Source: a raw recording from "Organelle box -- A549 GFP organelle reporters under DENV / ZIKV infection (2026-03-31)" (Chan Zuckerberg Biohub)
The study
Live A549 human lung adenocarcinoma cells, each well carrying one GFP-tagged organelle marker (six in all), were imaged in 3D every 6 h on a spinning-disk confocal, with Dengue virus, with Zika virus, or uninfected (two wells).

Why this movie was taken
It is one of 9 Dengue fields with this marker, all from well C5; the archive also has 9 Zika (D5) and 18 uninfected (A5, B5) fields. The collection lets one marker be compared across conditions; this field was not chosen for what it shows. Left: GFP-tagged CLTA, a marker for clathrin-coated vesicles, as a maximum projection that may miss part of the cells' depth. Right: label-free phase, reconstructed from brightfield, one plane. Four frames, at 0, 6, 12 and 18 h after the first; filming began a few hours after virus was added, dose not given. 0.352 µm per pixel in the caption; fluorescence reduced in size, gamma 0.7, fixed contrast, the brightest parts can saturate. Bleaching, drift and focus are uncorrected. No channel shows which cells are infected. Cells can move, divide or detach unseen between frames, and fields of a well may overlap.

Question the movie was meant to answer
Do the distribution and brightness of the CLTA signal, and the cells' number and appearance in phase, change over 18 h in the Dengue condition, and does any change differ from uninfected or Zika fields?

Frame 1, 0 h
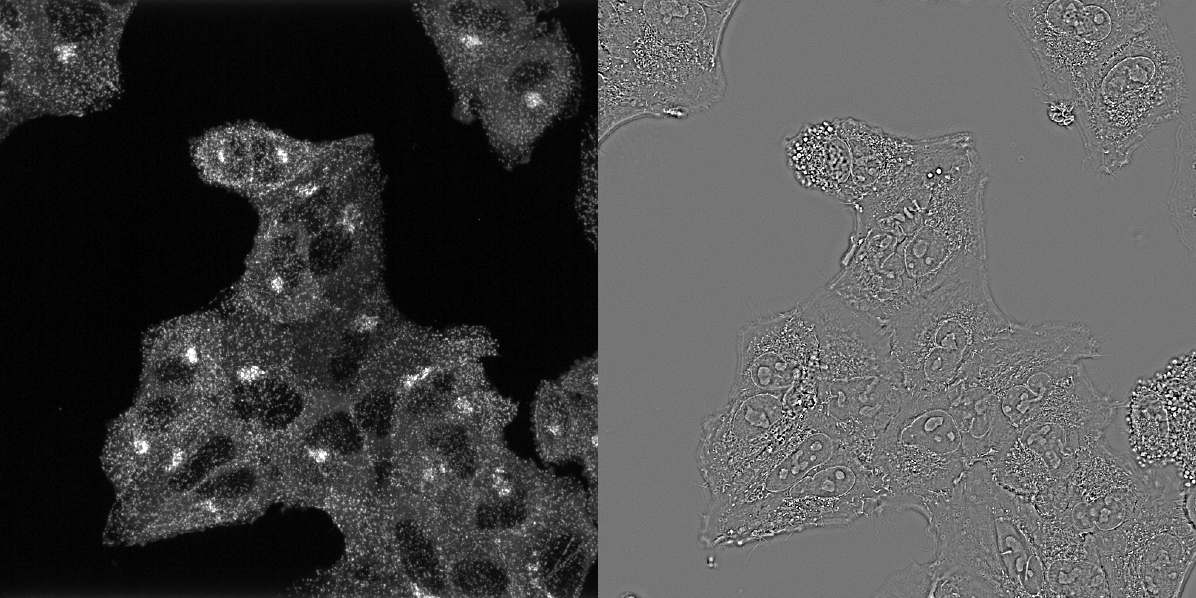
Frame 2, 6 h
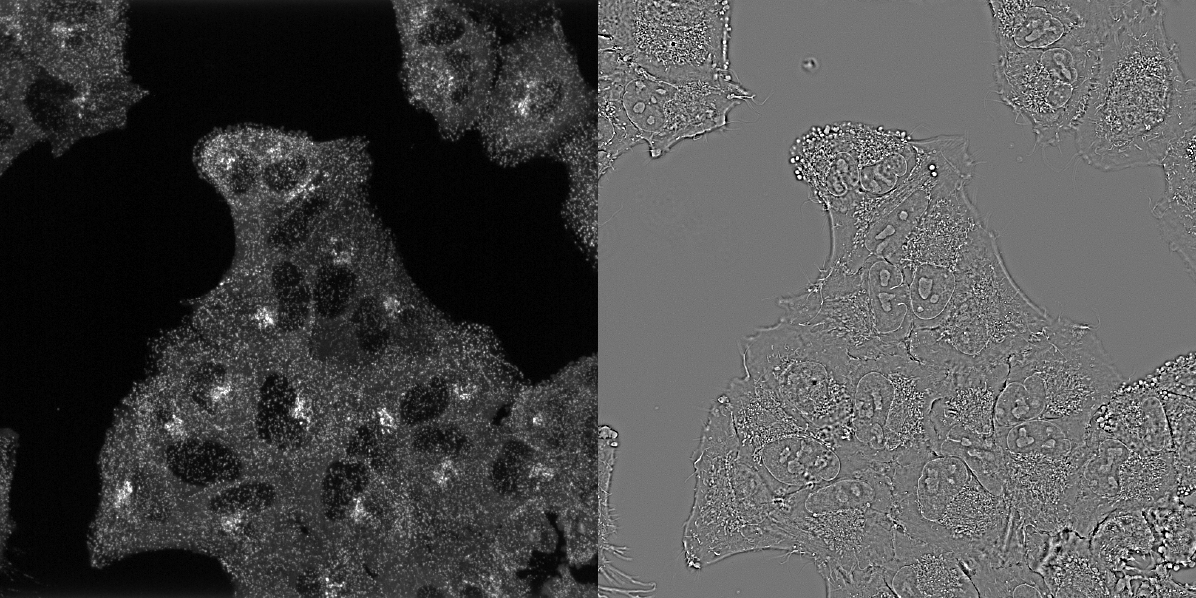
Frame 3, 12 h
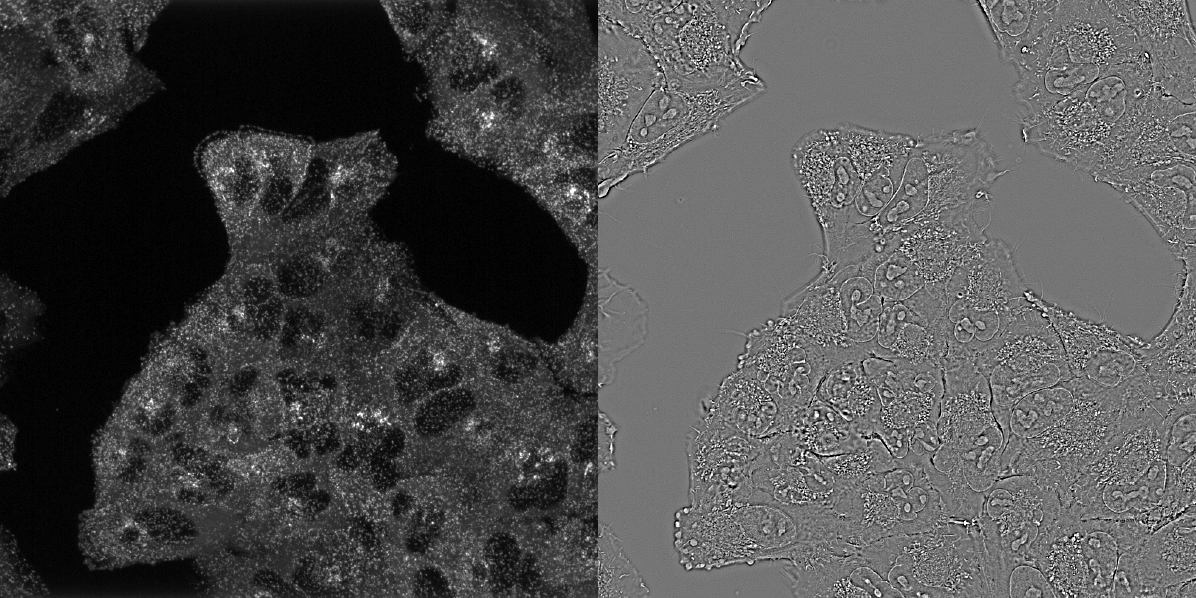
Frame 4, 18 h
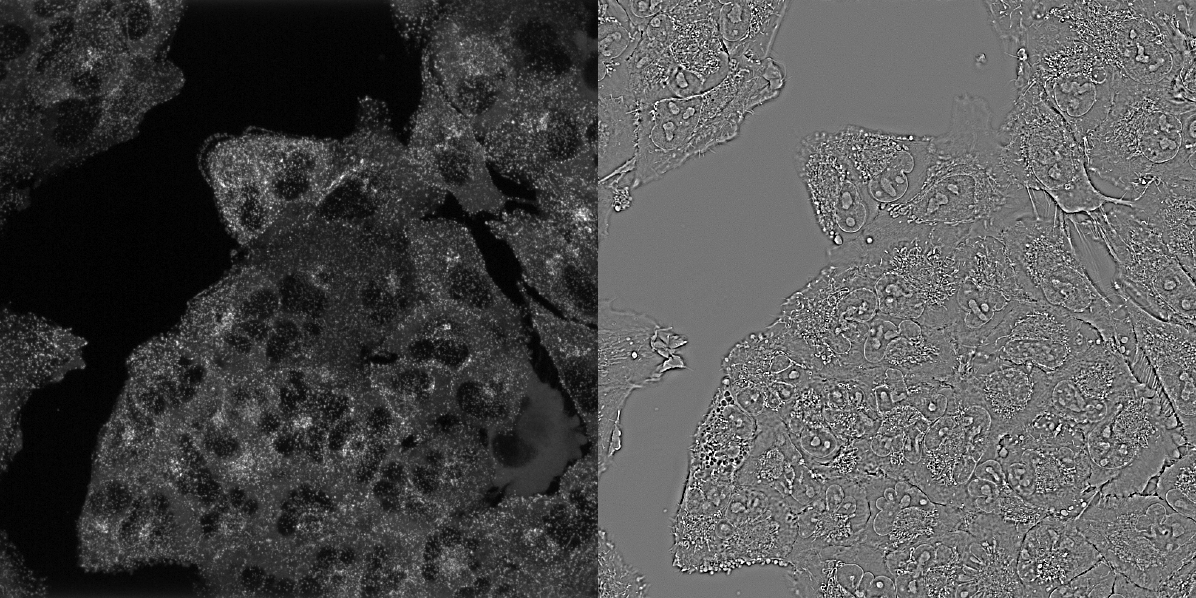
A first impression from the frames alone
The trans-Golgi/endosomal clathrin pool disperses early, more than in uninfected fields and alike for dengue and Zika. Seen: compact clusters at 0 h look looser at 6 h and are mostly dim and scattered at 12 and 18 h, while puncta persist. Measured in the earlier notes: very bright area falls to about 16% of its 0 h share here, 18% in a second dengue field and 16% in a Zika field, against 48-54% in three uninfected fields. Uniform bleaching would not change this relative measure. Inference: the juxtanuclear pool is affected more than the widespread puncta, by fragmentation of Golgi or recycling endosomes, altered adaptor recruitment, or cell rearrangement. Loosening already at 6 h and its likeness for two viruses also fit a shared entry, innate or inoculum-medium response, not only replication. One well per virus leaves well and focus effects open.

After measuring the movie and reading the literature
Clathrin patch by nucleus fades in virus wells
Over 18 hours the bright clathrin patch beside the nucleus weakened in three of three fields from a dengue and a Zika well, clearly more than in three fields from two uninfected wells, but with one well per virus the cause is untested.

The tests that would settle cause are missing: no infection marker, no Golgi or adaptor stain, no mock inoculum, one well per virus, and only projections. What follows is a description of two infected and two uninfected wells.

In A549 cells GFP-CLTA marks scattered puncta and a dense patch beside the nucleus, by established knowledge mostly clathrin on trans-Golgi and endosomal membranes. At 0 h almost every bright patch is strong in both groups, 44 of 45 in three virus fields and 37 of 38 in three uninfected fields. At 18 h, 19 of 68 remain strong with virus and 52 of 62 without. Dense area falls to 15-17% against 51-64%, and patches are about half the size though no rarer. Puncta elsewhere decline equally, 15-19% and 16-19%. Dengue and Zika fields look alike. So the observation stands in 3 of 3 virus and 0 of 3 uninfected fields.

Several measurements narrow it. Uninfected patches weaken too; at a fixed display level they fall to 25-29%. Without local normalisation, moderate thresholds do not separate the groups, and broad moderate enrichment is equal at 18 h. The effect is confined to the dense core. 'Early' is weak: 46 of 55 strong peaks against 43 of 45 at 6 h, with DENV_4 hardly changed. The clear separation comes by 18 h.

Could the data processing produce it? A maximum projection of limited depth could miss Golgi in taller, crowded cells, and this is not excluded. Against it, a coverage-matched pair still differs, and peaks near island edges alone separate, 457-532 against 741-857. Defocus large enough would erase the fine contrast that virus fields keep. Bleaching contributes to raw dimming only. No temporal averaging was applied; 6 h spacing hides divisions.

The likeliest cause, at about 60%, is remodelling of the Golgi region during infection. This is inference. Whether clathrin spreads or comes off membranes is unresolved: the local excess falls without a wider profile while broad enrichment persists. A shared inoculum response or a well, density or height effect together keep about a third of the probability.

The nearest paper I opened, PMC8648732, shows dengue and Zika dispersing the Golgi marker GM130 at 48 h in other cells; PMC8699624 places Golgi in and around the Zika viroplasm at 24 h. What remains new is a live clathrin time course in A549 cells. The next test is TGN46, AP-1 and viral antigen staining in replicate wells with mock and inactivated inoculum, plus full 3D stacks.

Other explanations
Shared inoculum, medium, entry or innate response, about 18%: for, the 6 h shift in both wells; against, peak strength keeps falling to 18 h. Mock inoculum absent, untested.
Well, density or cell height, about 17%: for, one well per virus and weaker interior peaks in uninfected2_0; against, coverage-matched DENV_6 and uninfected2_0 (0.57->0.74, 0.56->0.75) differ, and peaks within 100 px of an island edge alone still separate at 18 h, means 457, 514, 532 vs 741, 857, 834. Coverage and edge distance are only proxies for density and height; projection range is untested.
Focus, about 3%: blur bringing uninfected frames to 0.5-0.8% dense area (virus 0.4-0.5%) cuts fine contrast to about 0.015; virus fields keep about 0.20. 
Bleaching or saturation alone, about 2%: general dimming is real and inflates fixed-threshold loss in all wells, but does not explain the locally normalised gap. 
Cell division: may add, cannot be scored at 6 h spacing.

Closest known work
PMC8648732 (opened, passages read) is nearest: DENV and ZIKV, MOI 3, fixed at 48 h in Vero, BHK-21 and C6/36 cells; compact GM130 becomes diffuse; NS1 expression alone does so. Same: both viruses, compact juxtanuclear Golgi-region pool lost. Differs: cis-Golgi marker, fixed, later, no A549, no clathrin. 
PMC8699624 (opened, passages): ZIKV viroplasm with Golgi at its core and around it, bean-shaped nuclei at 24 h; DENV2 similar, apparently slower. No clathrin. 
PMC8435300 (opened, passages): Golgi barely visible by EM in ZIKV-infected glioblastoma cells. 
PMC8778788 and PMC7925091 (not opened; search extracts): TGN or Golgi break-up by influenza and HCV. 
Left as new: live CLTA time course in A549, with puncta spared. No such report turned up in the 10 searches allowed.

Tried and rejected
First cluster measurement gave no output, redone in a check. CLTA-dark void segmentation was too crude for nuclei: small voids at 18 h 62, 46, 57 virus vs 34, 26, 18 uninfected, but at 12 h 42, 44, 40 vs 39, 35, 17, overlapping nearly with uninfected2_0, and counts are not per cell; lobed nuclei are seen by eye in DENV_4, and uninfected2_0 has some too, so I do not use them as evidence. Low-threshold measures do not separate groups. Folders of movies I had not opened were listed in the sandbox; unused, to keep to the five-movie limit. Two last searches were refused.

